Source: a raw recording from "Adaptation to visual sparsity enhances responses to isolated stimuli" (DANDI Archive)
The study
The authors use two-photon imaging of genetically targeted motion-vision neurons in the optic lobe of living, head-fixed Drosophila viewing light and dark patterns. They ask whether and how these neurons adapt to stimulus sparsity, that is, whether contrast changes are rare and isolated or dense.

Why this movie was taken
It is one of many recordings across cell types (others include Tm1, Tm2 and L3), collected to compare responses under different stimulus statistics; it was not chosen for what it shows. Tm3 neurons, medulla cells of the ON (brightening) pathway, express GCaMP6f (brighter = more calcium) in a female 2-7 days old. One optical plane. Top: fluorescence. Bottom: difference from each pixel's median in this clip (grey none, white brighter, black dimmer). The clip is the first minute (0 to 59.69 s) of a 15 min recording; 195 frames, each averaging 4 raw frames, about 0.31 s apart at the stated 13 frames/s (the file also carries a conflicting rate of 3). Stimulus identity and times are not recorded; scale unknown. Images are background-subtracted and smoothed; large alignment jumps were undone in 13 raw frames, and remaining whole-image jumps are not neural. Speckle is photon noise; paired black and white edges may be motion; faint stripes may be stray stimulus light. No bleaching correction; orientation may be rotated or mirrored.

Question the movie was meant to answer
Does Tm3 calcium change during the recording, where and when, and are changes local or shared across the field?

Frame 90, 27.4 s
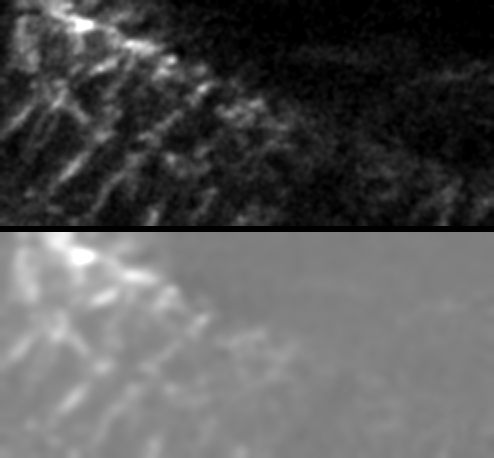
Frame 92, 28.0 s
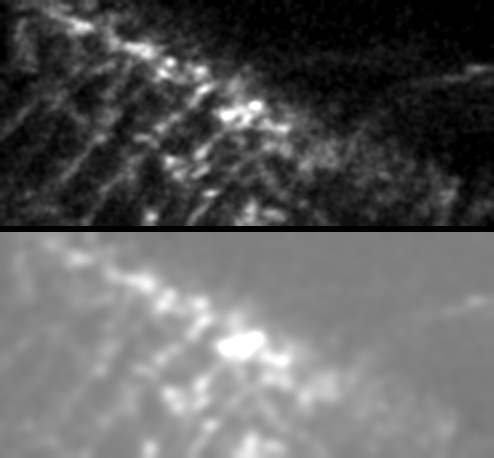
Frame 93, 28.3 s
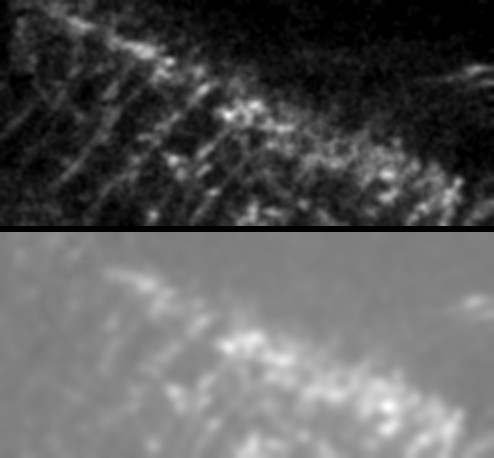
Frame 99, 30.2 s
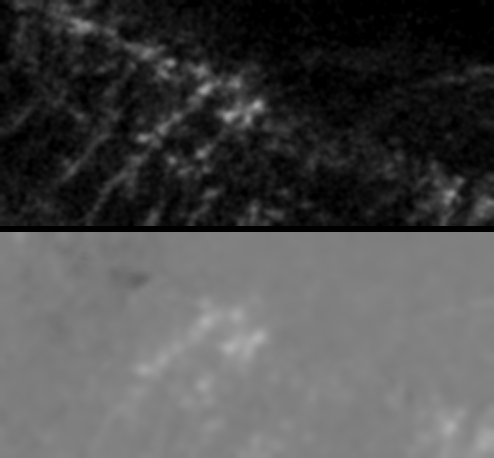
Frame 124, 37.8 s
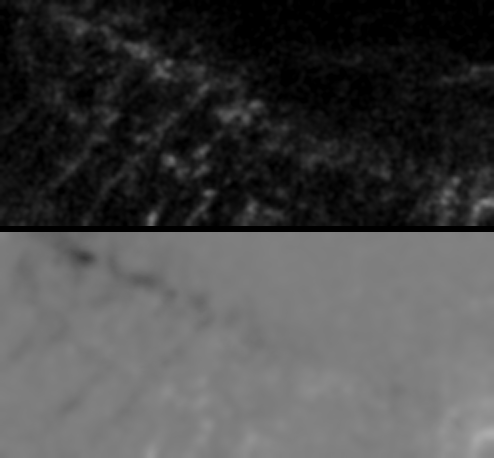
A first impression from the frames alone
Tm3 calcium crosses the columns in four waves, two in each direction. The frames show arbors peaking in turn from band to outer arbors at 27.4-28.6 s, in the reverse order at 38.2-39.7 s and 46.5-48.0 s, and in the first order again at 55.2-56.3 s, with columns behind the front dimming while columns ahead rise. Focus, bleaching or laser power cannot easily cause opposite changes along one layer in either order. From known retinotopy, a moving bright edge is the simplest cause. Spread of activity between columns is less likely because the order reverses, but darkness was not tested. The event gives a retinotopic readout that does not need the stimulus log.

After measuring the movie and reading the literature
Fly brain map lights up as patterns pass
Four times in the last half minute, activity swept across neighbouring columns of a fly's visual brain, twice one way and twice the other, most likely because something was moved across the screen, although the stimulus itself was not recorded.

The stimulus log and a recording in darkness, which would settle the cause, are not available. What moved across the screen is therefore inferred, not seen.

What is seen is clear. Tm3 cells form a sheet in which neighbouring columns look at neighbouring points of the visual world. In this one fly and one plane, 4 of 4 late waves light up that sheet in order: position and onset time agree with rho +1.00, -1.00, -1.00 and +0.92, and shifted data never do so. Columns behind the front fade while those ahead brighten. Movement, saturation and stray light are too small to account for it. Each frame averages four raw frames (0.31 s), while a crossing takes about 1-1.5 s; averaging and smoothing blur onsets but could not create an order, still less reverse it. Because the clip is one minute of 15, repetition is untested.

The waves in this movie lie on two axes about 34-44 degrees apart in the image, also when the two moved frames are left out. A Tm2 fly agrees, Tm1 is unsettled, and L3 does not. Four directions of motion is thus a likely reading, not an established one.

The strongest evidence on cause is timing. In 3 of 3 recordings of other cell types (Tm1, Tm2, L3; other subjects) the order is the same and the times lie within 2.0 s of those in Tm3, which random schedules rarely match (p about 1e-4 or less each). All four open with the same roughly 2 s rhythm. Against this, 0 of 2 other Tm3 movies share the schedule: one has alternating sweeps about 20 frames apart, the other, starting at 3.3 min, only three ordered events in one direction. A different protocol would explain both, but cannot be checked. Ordered events also appear in the opening block in three movies, and mean traces correlate weakly between movies.

The source record does not mention sweeps; the paper was not found, so its Methods are unread. The nearest result I opened, PMC10115446, describes a retinotopic wave of calcium in T3 cells as a bar sweeps the retina. Moving edges in four directions are used to start T4/T5 recordings in PMC13211874. What remains is the same phenomenon in Tm3, with the stimulus unknown.

A weak lead is that ON and OFF cell types are crossed within 0.8 s of each other, from one movie each; a thin bar would do this too. The finding is real, ordinary in kind, and mainly useful for recovering stimulus timing.

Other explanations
1) Spread between columns or spontaneous waves: shared schedule in 4 of 4 movies with the opening block speaks against it; absence from 2 of 2 other Tm3 movies would fit it but also fits another protocol. About 2%. 2) Motion, focus or laser drift: shifts about 2 px or less except frames 127-128; different bins change in opposite directions at once. Below 1% as cause. 3) Stray stimulus light: far from the tissue, background in five of six strips rises only 1.5-25 raw units while tissue rises 174-303; the sixth strip rises 63-109 but includes the faint fibres at upper right. Background peaks are not in clean wave order. This replaces my earlier 1.8-fold background figure, which included those fibres. About 1% as main cause. 4) One axis, two directions, with front angle altered by speed, polarity or adaptation: about 30%; excluded statistically within the main movie but L3 does not support two axes. 5) Eye or head movement over a static scene: does not fit shared schedule. Below 1%.

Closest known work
Nearest: PMC10115446 (opened, passages): T3 columnar cells show 'a robust retinotopic wave of activation as the bar swept across the retina' (text, citing its Figure 1C and Video 1; not viewed); ON and OFF bars in two directions, dark bars in four cardinal directions. Same: travelling calcium wave over columnar optic-lobe cells in both directions. Differs: T3, known stimulus. Left as new: only that Tm3 (with Tm1, Tm2, L3) shows the same, with the stimulus unknown. PMC13211874 (opened, passages): T4/T5 recordings start with ON and OFF edges moving in four directions for ROI selection; other cells. PMC8967382 (opened, passages): ON moving edges in first-order interneurons; retinotopic layout stated; no travelling wave in the passages. PMC8371135 (opened, passages): bar receptive fields in Tm9, Tm4; no travelling wave in the passages. PMC7485980 (opened, passages): flashes in L2; not relevant to sweeps. PMC6845231 (not opened, listed): ON selectivity.

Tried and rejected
Suppression ahead of the front: low baseline beforehand. Registration artefact: the axis difference survives removal of frames 127-128. Chance ordering: shift null. Chance shared timing: random-schedule null. Stray light: strips outside tissue. Time-map correlations hardly separate one axis from two. Mean-trace correlations across movies were low (0.37 at best) and went against a simple shared time course; wave times were compared instead. Blind scan for ordered sweeps also flagged opening-block events: 1 in Tm3, 2 in Tm1, 1 in L3, 0 in Tm2; perhaps delayed responses across the field, not explained here.

